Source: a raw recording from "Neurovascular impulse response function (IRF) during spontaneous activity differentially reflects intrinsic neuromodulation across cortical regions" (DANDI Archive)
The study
The authors image the dorsal cortex of awake, head-fixed mice through a wide-field microscope and ask whether the coupling between neuronal activity and blood vessels depends on neuromodulators and arousal, and how it differs across cortical regions.

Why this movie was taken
It is one of many spontaneous-activity runs, not chosen for its content; there is no stimulus. Female Thy1-jRGECO1a mouse Thy1_207, one of two imaged hemispheres, front up, midline at left. Four simultaneous panels of the same field, left to right: neuronal calcium (jRGECO1a), acetylcholine (GRAB-ACh), total hemoglobin change (blood volume), deoxyhemoglobin change; brighter means more. Each panel has its own fixed linear grey scale. Processed change-from-baseline data, smoothed, two frames averaged, about 0.2 s per frame, 0 to 37.2 s; black is outside the mask. Single cells are not resolved; no spatial scale. Vessel outlines or dimming in panels 1-2 can be artefacts of vessel dilation. Pupil, recorded separately: about 0.23 of eye diameter until 10.5 s, larger afterwards, peaking near 0.48 at 18-21 s, back near the run median (0.27) by about 33 s. Whisking stayed low (at most 0.19 of run maximum in 1.5 s means).

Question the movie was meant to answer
How do calcium, acetylcholine and hemoglobin signals change over time and across the cortex, and how do they relate to each other and to pupil size?

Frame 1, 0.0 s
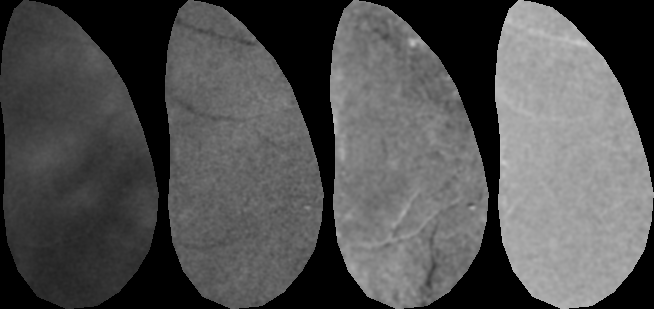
The dorsal cortex of one hemisphere is in a quiet, low-arousal state, with a small pupil (about 0.23 of eye diameter) and little whisking. Excitatory neurons carrying jRGECO1a under Thy1 report pooled spiking-related calcium, while GRAB-ACh reports acetylcholine, known to come mainly from basal forebrain axons. Active neurons, interneurons and astrocytes normally signal arterioles to dilate. About a second later, incoming blood raises total hemoglobin and usually washes out deoxyhemoglobin, because flow outpaces oxygen use. Acetylcholine, and the noradrenaline that also rises with arousal, can change both neuronal firing and vessel tone, so the recording asks whether this coupling holds across regions as the pupil changes.

Neuronal calcium is low but not uniform: faint, broad patches along the frontolateral edge and near the midline at mid-hemisphere stand out from darker posterior cortex, consistent with patchy spontaneous activity. Acetylcholine is nearly even; the dark frontal lines match vessels in the deoxyhemoglobin map, so they probably reflect hemoglobin absorption rather than local transmitter loss. Blood volume is mixed, with a branching posterior surface vessel raised beside a lowered edge. It runs to the midline like a draining vein, so slight brain displacement explains the paired edges better than arterial dilation. Deoxyhemoglobin is nearly uniform in tissue but higher along the frontal vessels, probably veins. One frame cannot show whether vessels follow earlier neuronal activity.

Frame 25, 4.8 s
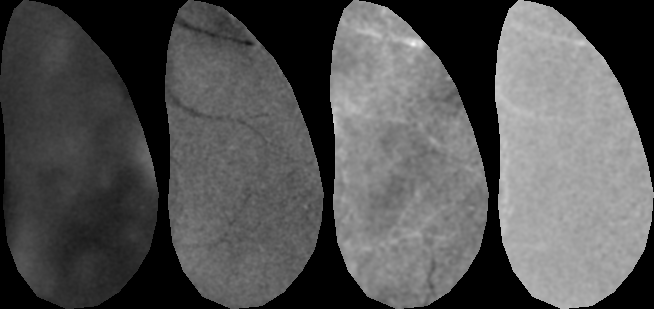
While arousal is still low, excitatory neurons fire in brief local bursts and acetylcholine comes in short pulses. Calcium shifts between patches within a second. A lateral mid-hemisphere patch flares at 1.4 s, and at 3.2 s it fires as strongly again, now jointly with frontomedial cortex, and is gone by 3.6–4.0 s. These areas are probably lateral somatosensory and secondary motor cortex, known to be reciprocally connected, so the joint burst may reflect that circuit.

GRAB-ACh signal jumps across the hemisphere at 1.0, 2.8 and 4.6 s, most of all frontomedially, and fades within about half a second. Each pulse coincides with a small, broad calcium rise, as phasic basal forebrain release would predict, although blood volume dips slightly in the same frames. Between pulses the frontal signal sinks. Its dark lines strengthen when deoxyhemoglobin rises in the same vessels at 3.0 s, supporting absorption as their cause.

Total hemoglobin is lowest frontolaterally until 2.0 s, then climbs through 4.8 s in frontal and medial tissue. This starts before the 3.2 s burst but after weaker frontolateral firing at 1.4–1.6 s, so coupling is partial and slow vasomotion could contribute. The lateral bursts leave no equally clear tissue rise. The posterior vein flips between light and dark edges, fitting slight brain movement.

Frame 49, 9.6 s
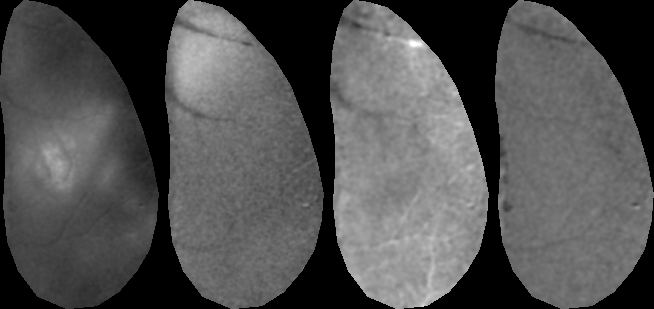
The cortex starts a shift in state: frontomedial acetylcholine and blood volume rise first, then medial neurons burst, all before the recorded pupil dilation at 10.5 s. Until 8.8 s excitatory neurons fire in brief patches, mostly frontolateral and lateral, probably motor and somatosensory. Frontal GRAB-ACh signal, apart from a short pulse at 6.2 s, sinks to its lowest at 8.6 s, jumps at 9.0 s and keeps climbing, suggesting local release from basal forebrain axons. In other mice, cholinergic and noradrenergic axons also become active before the pupil dilates (PMC5105162). At 9.6 s, about 0.6 s after that jump, a much stronger burst fills medial mid-hemisphere cortex, possibly the hindlimb or trunk area, with an anterolateral patch.

Blood volume climbs by about 1 µM across the hemisphere between 8.8 and 9.4 s, and deoxyhemoglobin falls from 9.0 s, most steeply at 9.6 s. Both begin before the burst and are far wider, so a hemisphere-wide flow increase linked to arousal, or a systemic blood change, fits better than local coupling. The nearly even deoxyhemoglobin fall cannot alone explain the confined acetylcholine rise.

The posterior surface vessels flip within a second and show paired light-dark edges, so slight brain movement is likely.

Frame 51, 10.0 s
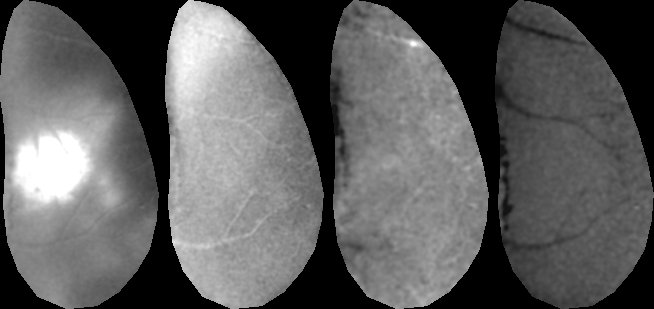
Excitatory neurons in medial mid-hemisphere cortex are recruited explosively, while acetylcholine appears to rise far beyond them. The burst grows from a core at 9.6 s to a broad patch that saturates the display at 10.0 s, so its true peak is hidden. A weaker lateral patch and a modest hemisphere-wide calcium rise join it. If this is hindlimb or trunk cortex, a postural movement is a plausible trigger despite low whisking, but body movement is not recorded here.

GRAB-ACh signal climbs frontomedially, then across the hemisphere, as a broad basal forebrain discharge would produce, ahead of the recorded pupil dilation. Lower absorption probably adds to it: veins draining toward the midline lose deoxyhemoglobin and turn from dark to bright in the GRAB-ACh map. Deoxyhemoglobin falls only slightly more at the front, too little to account for the frontal peak.

Tissue blood volume slips back, with no local rise under the burst yet, so the washout now under way belongs to the hemisphere-wide flow change that began before it. Both hemoglobin signals drop along the midline. Large draining veins empty like this at movement onset in other mice (PMC11931294), though brain displacement could look the same.

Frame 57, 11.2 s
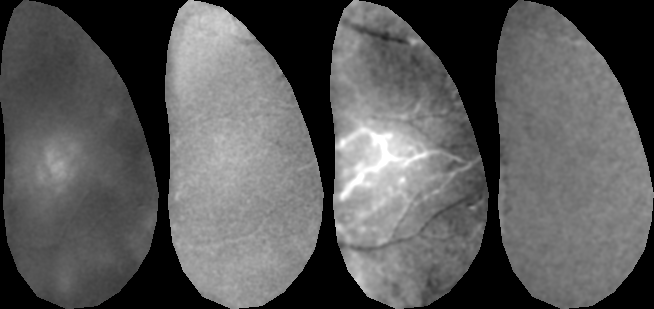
Arteries now dilate over the medial cortex that has just fired, a clear case of local neurovascular coupling. Excitatory neurons stay maximally active until 10.2 s, drop by about half, rekindle strongly at 10.8 s and are still firing in a shrinking core at 11.2 s. Total hemoglobin begins rising there at 10.4 s, about 0.8 s after the burst began, and is still climbing. A branching tree leads, with the surrounding tissue filling too. Its main trunk has no deoxyhemoglobin trace, so it is probably a pial artery.

Frontolateral blood volume falls instead, although frontal GRAB-ACh signal is strong at 10.2 and 10.8 s. Acetylcholine alone therefore does not set volume here; noradrenergic constriction as the pupil starts to dilate is one possibility.

Deoxyhemoglobin recovers only about halfway by 11.2 s, with no washout confined to the burst yet. GRAB-ACh signal peaks again with calcium at 10.8 s, then fades, so falling release and returning absorption may both contribute. Paired vessel edges around 10.4–11.0 s suggest some brain movement.

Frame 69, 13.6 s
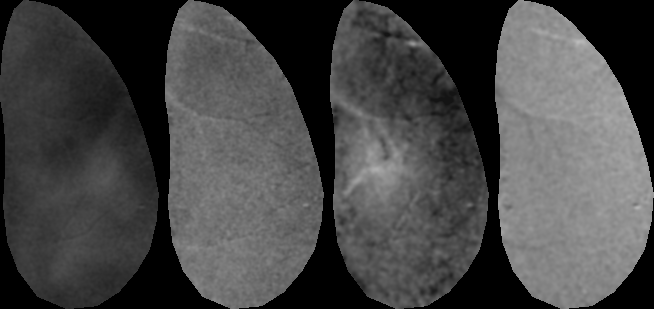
Local neurovascular coupling plays out over medial cortex, then gives way to a wider vascular retreat while the pupil is moderately dilated. Total hemoglobin peaks there at 11.6–11.8 s, about 2 s after the burst began. By 12.0–12.4 s the veins draining to the midline and the medial tissue lose deoxyhemoglobin. This is the washout missing at 11.2 s: arterial inflow exceeds oxygen use, and the oxygen-rich blood then reaches the veins.

A small posterior patch, probably visual or retrosplenial, fires at 11.6 s while medial neurons are quiet. The medial neurons fire again at 12.2–12.4 s, together with another frontal GRAB-ACh rise, and both fade by 13.2 s. This repeated pairing hints at a shared arousal or movement drive. Medial blood volume only pauses in its fall at 12.6–13.0 s, with no clear second rise, although the first took about 0.8 s. Noradrenergic constriction or vessels recovering from the first dilation could mask it.

At 13.6 s deoxyhemoglobin rises hemisphere-wide while frontolateral volume is low, suggesting reduced flow, though a systemic change is possible. The added absorption may deepen GRAB-ACh dimming.

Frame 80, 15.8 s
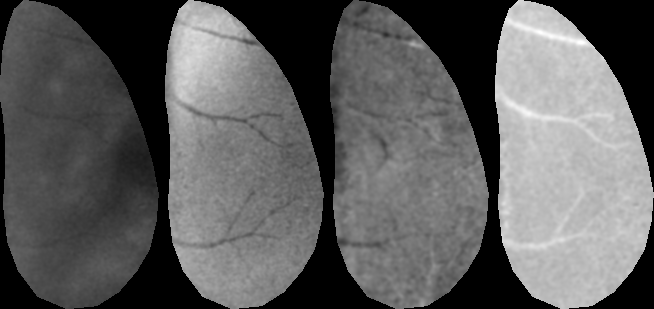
Frontal acetylcholine now appears to come in repeated pulses while the pupil eases back slightly, and the cortex loses its local vascular response. GRAB-ACh signal jumps in frontomedial cortex at 13.8–14.0 s, sinks by 15.0 s, then climbs again from 15.4 to 15.8 s. Deoxyhemoglobin rises during both climbs, which would darken the map, so lower oxygenation-dependent absorption cannot explain these pulses; absorption does fit the darkening veins.

The first pulse coincides with a brief medial burst and a broad calcium rise, again pairing acetylcholine with medial firing. Between the pulses excitatory neurons follow a different rhythm: frontomedial and lateral patches, resembling the pair at 3.2 s, strengthen to 15.0 s, when acetylcholine is lowest, and are gone by 15.4 s. Acetylcholine may therefore sometimes accompany a quieting of patchy synchrony.

The medial blood-volume rise fades into its surroundings by 15.8 s. Volume bottoms hemisphere-wide at 13.8 and 15.2 s, lowest frontolaterally, then recovers. Deoxyhemoglobin climbs unevenly to a high level in veins and tissue, so slower flow, perhaps from noradrenergic constriction, or a systemic oxygen drop is more likely than blood pooling.

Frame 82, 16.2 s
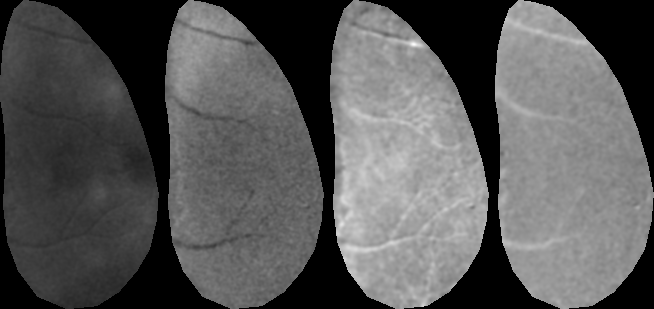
The whole hemisphere fills abruptly with oxygen-rich blood, following the frontomedial acetylcholine pulse that began at 15.4 s. Total hemoglobin rises by about 1.3 µM nearly everywhere within 0.4 s, while deoxyhemoglobin falls from high to intermediate, so oxyhemoglobin must have increased. The draining veins brighten in the volume map almost as fast as the tissue, too quickly and widely for blood passing from locally dilated arterioles. The same order, frontal acetylcholine then hemisphere-wide filling, preceded the 9.6 s burst, so an arousal-linked change in flow or blood pressure is likely; breathing or movement could contribute. Pupil size is still in a shallow trough between dilations. This rapid reversal also weakens my 15.8 s suggestion of sustained noradrenergic constriction.

Excitatory neurons do not explain it: medial calcium falls, and only a small lateral patch, probably somatosensory, appears at 16.2 s, after volume has started to rise. The patches ending at 15.0 s could contribute, but were far more confined.

GRAB-ACh signal falls broadly and its frontomedial pulse subsides. Falling deoxyhemoglobin cannot cause that dimming, but greater total absorption could; the shrinking frontal excess suggests that acetylcholine is also declining.

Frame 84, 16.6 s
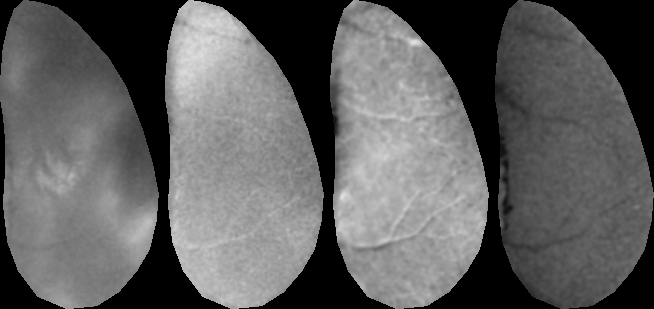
Excitatory neurons are recruited again across much of the hemisphere, alongside a broad acetylcholine rise, repeating the combination seen at 9.6–10.0 s just as the pupil starts its second and larger dilation. Calcium rises by 16.4 s in the same medial mid-hemisphere area, then by 16.6 s is strongest at the posterolateral edge, with medial and frontomedial cortex also active; anterolateral cortex and a mid-lateral strip stay lower. As before, a frontal acetylcholine pulse and a hemisphere-wide volume rise came about a second earlier. This recurrence favours a shared arousal or movement drive, though not one obligatory for every acetylcholine pulse.

GRAB-ACh signal climbs everywhere, most at the front. Its veins turn from dark to faintly bright as they lose deoxyhemoglobin, so reduced absorption contributes, but the fairly even deoxyhemoglobin fall cannot explain the frontal excess. The decline I inferred at 16.2 s was therefore only a brief trough.

Deoxyhemoglobin plunges while tissue volume stays high, so oxygenated blood is replacing it. The fall began before this burst and includes the midline, suggesting the same hemisphere-wide flow change plus draining-vein emptying or brain movement; any local dilation is still too early to expect.

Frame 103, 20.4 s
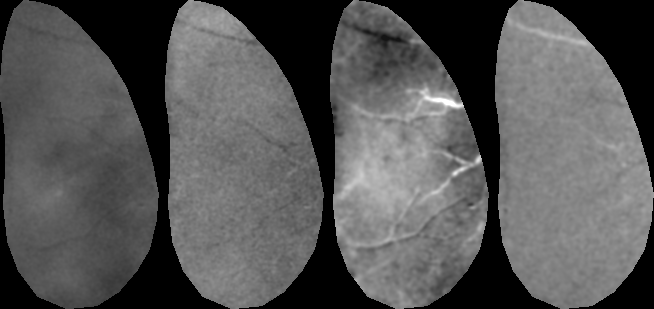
Excitatory neurons in medial mid-hemisphere cortex fire their longest burst yet, and local neurovascular coupling returns at peak pupil size. Calcium saturates the display there from 17.2 to 18.6 s, weakens by 19.4 s, flares at 19.8 s and is low by 20.4 s. Anterolateral neurons join late, strongest at 18.4–18.8 s. Frontal GRAB-ACh signal follows a similar course and itself saturates. It stays high at 18.4 s although deoxyhemoglobin is rebounding, so acetylcholine release is likely.

Branching arteries over the active medial cortex fill by 17.8 s, and their upper lateral trunk, which has no deoxyhemoglobin trace, goes on brightening to about 19.4 s as the medial branches fade. This fits dilation spreading upstream, as measured in pial arteries of other awake mice (PMC7481125). A separate anterolateral trunk and its tissue fill from about 18.2 s and stay full, probably answering the anterolateral firing. Frontal tissue loses blood volume although its calcium is also raised, so coupling fails there; regional noradrenergic constriction or blood diverted elsewhere is possible.

Deoxyhemoglobin is lowest at 17.2–18.0 s, then rises hemisphere-wide, even where medial volume remains high, so a wider swing overlies the local response. The frontal vein gains deoxyhemoglobin while losing total hemoglobin, fitting reduced frontal flow.

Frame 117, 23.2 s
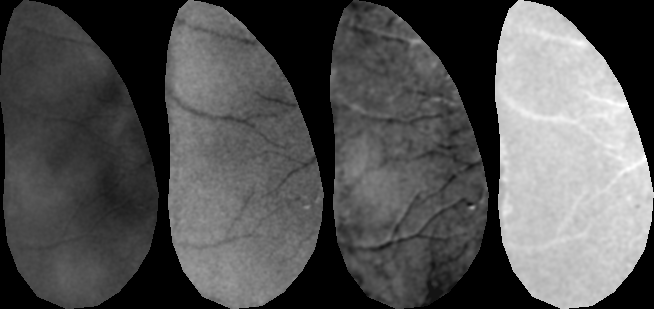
The medial neurons fire one more brief burst as the pupil passes its peak, and the vascular response then unwinds. Blood volume first drops across the hemisphere to a trough at 21.0–21.2 s. At 21.2–21.4 s calcium rises in medial mid-hemisphere cortex and a posterior patch, probably visual or retrosplenial, and is gone by 21.8 s. GRAB-ACh signal jumps frontomedially with it, despite rising deoxyhemoglobin, supporting release. It rises again at 23.2 s with only weak calcium, though lower total hemoglobin may then brighten it.

Blood volume rises broadly at 21.6–22.2 s, frontal tissue included, as deoxyhemoglobin falls; both reverse by 23.2 s. In each swing volume turns about 0.4 s before deoxyhemoglobin, as expected if blood flow across the hemisphere rises and falls; arousal, breathing or blood pressure could drive it. The medial excess predates the burst, so a new local response cannot be separated from it.

The mid-lateral trunks lose their extra volume by about 22 s and the anterolateral trunk by 23.2 s, fitting arteries narrowing back. The lower and anterolateral trunks then gain deoxyhemoglobin along nearly the same course, so small veins probably run beside them; the upper trunk shows little of this.

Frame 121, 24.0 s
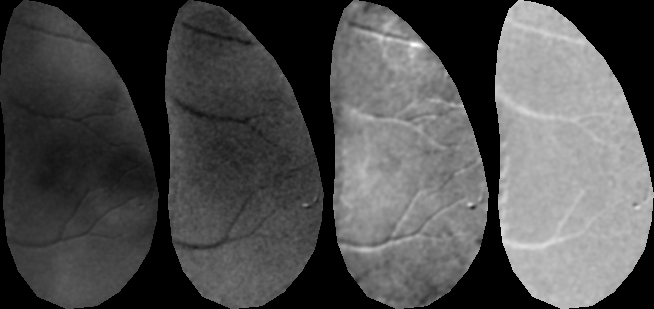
Acetylcholine ebbs and medial neurons fall quiet as the pupil recovers from its peak, while oxygen-rich blood refills the hemisphere. GRAB-ACh signal drops everywhere and loses its frontomedial excess by 23.6 s, before most of the blood-volume rise. Release has therefore probably declined, although high deoxyhemoglobin initially, then growing blood volume, also darken the map.

Excitatory activity shifts forward: a frontolateral patch, probably motor cortex, appears at 23.4 s and persists weakly to 24.0 s, again patchy firing while acetylcholine is low. Total hemoglobin climbs from 23.6 s by about the same amount over the frontolateral patch as over quiet medial and lateral cortex, so no local response to this firing can be separated yet. Deoxyhemoglobin peaks at 23.4 s and then falls hemisphere-wide, repeating the swing of 16.2 and 21.8 s, this time following the small frontal acetylcholine pulse at 23.2 s.

The vessels flip from dark to light-edged within 0.8 s along both arteries and veins, so some brain movement accompanies the refill.

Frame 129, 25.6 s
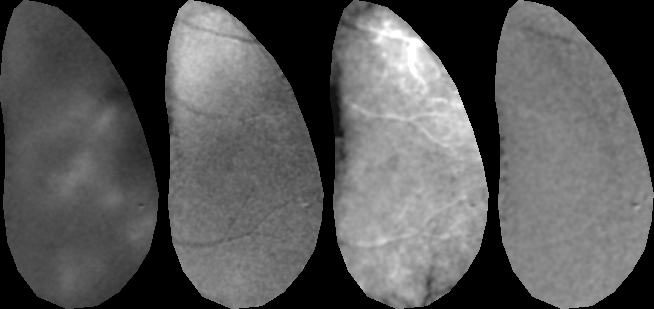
Excitatory neurons along the frontolateral and lateral cortex fire, and arteries then dilate over much of the same territory, the clearest frontal neurovascular coupling so far. The frontolateral patch strengthens at 24.2–24.6 s and persists to 25.2 s; a lateral burst, probably somatosensory, joins it at 24.2–24.6 s, and both have faded by 25.4 s. Total hemoglobin climbs along a branching frontolateral vessel, probably an artery, and by 25.2–25.4 s in anterolateral tissue, about 1 s after the lateral burst appeared, while medial volume stays lower. Deoxyhemoglobin falls hemisphere-wide, but by 25.6 s the frontal vein drops below its surroundings, fitting local washout. Frontal constriction, if present earlier, was not lasting.

Frontomedial GRAB-ACh signal stays low until 25.0 s, then jumps by 25.4 s and spreads. Growing blood volume would dim it, so release is likely. As at 15.0 s, patchy firing accompanies low acetylcholine and ends as acetylcholine rises, while activity shifts to small mid-hemisphere patches. Volume also rises across the whole hemisphere with this pulse, so part of the filling is not local.

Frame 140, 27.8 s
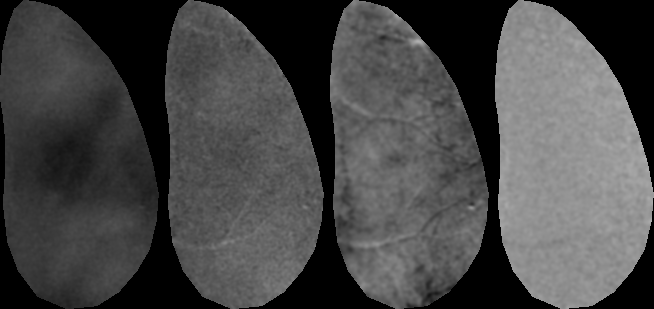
The hyperemia that followed frontolateral firing reaches the veins, then collapses across the hemisphere as excitatory neurons fall quiet. By 26.4 s the transverse veins draining to the midline have lost deoxyhemoglobin sharply while holding extra total hemoglobin, so oxygen-rich blood fills them. The branching frontolateral vessel stays full without a matching deoxyhemoglobin trace, supporting an artery. The washout spans the hemisphere, so a wider flow swing still overlies local coupling.

Neurons fire broadly at 26.2–26.8 s, strongest at 26.6 s in medial mid-hemisphere and anterolateral cortex, with frontomedial GRAB-ACh signal high from 25.6 to 26.6 s. Washout brightens its veins, but the frontal excess suggests release; both signals are fading by 27.0 s. Whisking is at its highest of the run shown here (0.19) and the pupil widens slightly (0.34 to 0.38), so this is a small arousal episode with the same order as at 9.0 and 15.4 s: frontal acetylcholine and volume first, medial burst second. No clear local volume rise answers it; volume falls, least medially, while deoxyhemoglobin climbs evenly, suggesting slower flow or a systemic oxygen drop.

By 27.8 s medial mid-hemisphere neurons are quieter than their neighbours, probably a local lull after repeated bursts, since the even deoxyhemoglobin cannot explain that patch.

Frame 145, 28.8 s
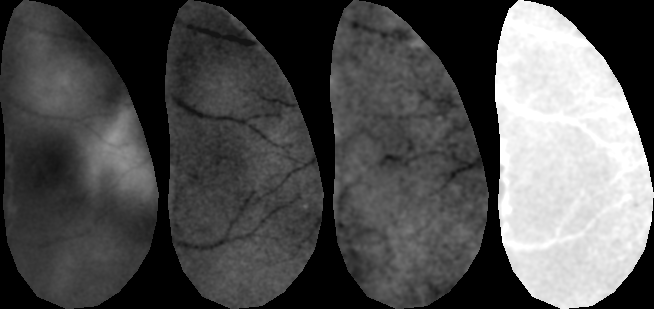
Excitatory neurons resume patchy, paired firing as arousal wanes, while the whole hemisphere loses oxygenated blood. Lateral neurons, probably somatosensory, are quiet until 28.4 s, then burst by 28.6 s alongside a frontal, probably motor, patch, much like the pair at 3.2 s; medial mid-hemisphere neurons stay silent. GRAB-ACh dims without a frontomedial pulse, again linking such firing to low acetylcholine, although absorption clearly darkens the veins and part of the tissue. A faint frontal brightening mirrors calcium, so weak local release or signal bleed-through is possible.

Total hemoglobin falls across the hemisphere to a trough at 28.4–28.6 s and hardly recovers. Deoxyhemoglobin keeps climbing steadily, from before the burst, and saturates the display in veins by 28.8 s. More deoxyhemoglobin in less blood means slower flow or a systemic oxygen drop, such as a breathing pause, rather than local oxygen use. Branching lateral vessels lose volume by 28.4 s, including a trunk without a deoxyhemoglobin trace, suggesting narrowed arteries, though paired edges elsewhere indicate movement. Any dilation to this burst is not yet due.

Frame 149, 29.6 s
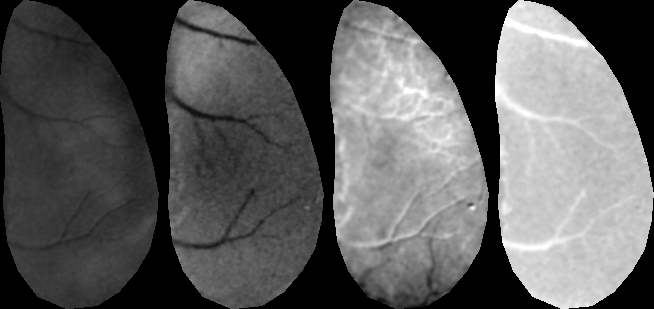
Local neurovascular coupling answers the paired burst: arteries fill over frontolateral and anterolateral cortex about 1 s after those neurons fired. Lateral calcium fades by 29.0–29.2 s. Total hemoglobin then climbs, outlining a looping vessel network by 29.4 s and brightening sharply by 29.6 s. The network has no matching deoxyhemoglobin trace, so it is probably interconnected pial arteries, which are known to form such loops. Volume lags over the recently silent medial patch and at the posterior pole, so the response is regional. Yet deoxyhemoglobin falls hemisphere-wide while the veins stay high, so a systemic recovery probably overlies a local washout that has not clearly arrived.

GRAB-ACh signal jumps at 29.4 s, mostly frontomedially, then partly subsides. Deoxyhemoglobin changes little from 29.2 s and rising volume would darken the map, so release is likely. The medial calcium lull evens out as it rises, again placing acetylcholine at the end of patchy firing. Edged posterior vessels suggest slight brain movement.

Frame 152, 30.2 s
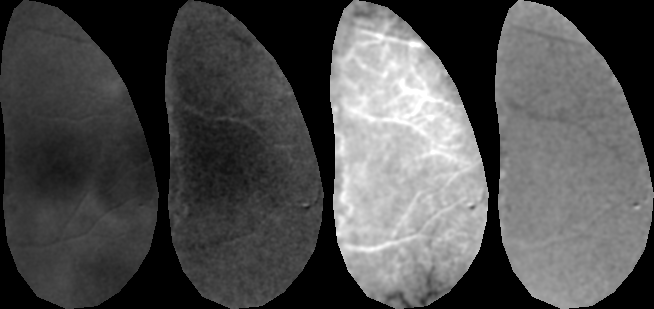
The hyperemia that followed the paired burst passes into the veins, bringing the local washout that was missing at 29.6 s. Total hemoglobin saturates the display over frontolateral cortex at 30.0 s, then eases in the tissue as the frontal and mid-hemisphere veins fill by 30.2 s. These veins swing from high deoxyhemoglobin to below their surroundings, about 1.6 s after the burst, while the posterior vein stays slightly high, so oxygen-rich outflow is regional. Volume also rises over silent medial cortex and deoxyhemoglobin falls everywhere, so a hemisphere-wide swing still contributes.

Posterolateral neurons, probably in parietal or higher visual cortex, fire in a band at 29.8–30.0 s that fades by 30.2 s, when a small frontolateral patch appears. Medial neurons fall silent again, so the end of their lull at 29.6 s was only brief.

The frontomedial GRAB-ACh pulse of 29.4 s ebbs steadily and is gone by 30.0 s; by 30.2 s the signal is low everywhere. Growing volume darkens it, but volume is highest frontolaterally while the dimmest area is medial, near the calcium lull, so acetylcholine has probably fallen. Patchy firing began during this decline, loosening the link with low acetylcholine.

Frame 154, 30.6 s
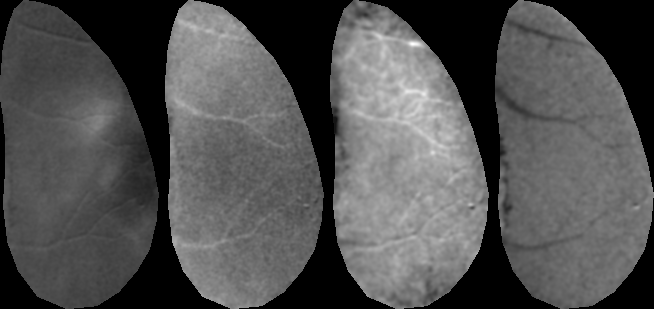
Acetylcholine probably surges again while the pupil is still shrinking, as the hyperemia from the earlier paired burst recedes. GRAB-ACh signal climbs across the hemisphere by 30.4 s and further by 30.6 s, strongest frontomedially and weakest at mid-hemisphere. Falling total and deoxyhemoglobin both lift the map, and the posterior vein turns from dark to bright, but the nearly even tissue deoxyhemoglobin cannot explain the frontal excess.

Medial neurons leave their lull by 30.4 s, then anterolateral neurons, probably somatosensory or motor, burst at 30.6 s with a weaker band behind them, while the far lateral edge stays quiet. Here patchy firing strengthens as acetylcholine rises, further weakening the opposition I proposed earlier.

Total hemoglobin falls broadly while deoxyhemoglobin drops to 30.4 s and then stays low, so blood remains oxygen-rich as volume eases. The washout now includes the posterior vein, so the regional outflow I inferred at 30.2 s was partly a difference in timing. Midline loss of both hemoglobin signals again suggests draining veins emptying or movement; dilation to the new burst is not yet due.

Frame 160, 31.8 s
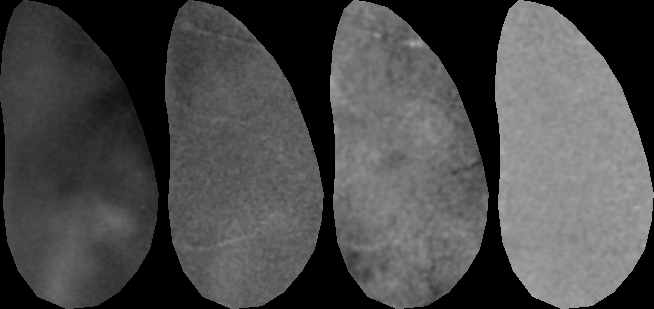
Excitatory activity passes from region to region while acetylcholine ebbs and the hyperemia collapses. The anterolateral burst lasts to about 31.0 s, spreads to medial mid-hemisphere cortex at 31.0 s and appears weakly at the lateral edge at 31.2 s. After a lull, posterior neurons, probably visual, fire at 31.8 s.

GRAB-ACh signal peaks at 30.8 s, then falls sharply by 31.0 s, when both hemoglobin signals have changed little, so release has probably declined. Frontomedial cortex becomes darkest by 31.6 s although volume is falling and deoxyhemoglobin is nearly even, supporting a local acetylcholine drop.

Total hemoglobin rebounds everywhere at 30.8 s, so the decline I noted at 30.6 s was brief, and the midline loss that vanishes with it was probably movement. Posterior veins fill with oxygen-rich blood to 31.6 s. At 31.4 s anterolateral tissue keeps slightly more volume than elsewhere, about 0.8 s after its burst, perhaps a local response. Volume then drops as deoxyhemoglobin rises evenly, another hemisphere-wide swing that hides any longer coupling.

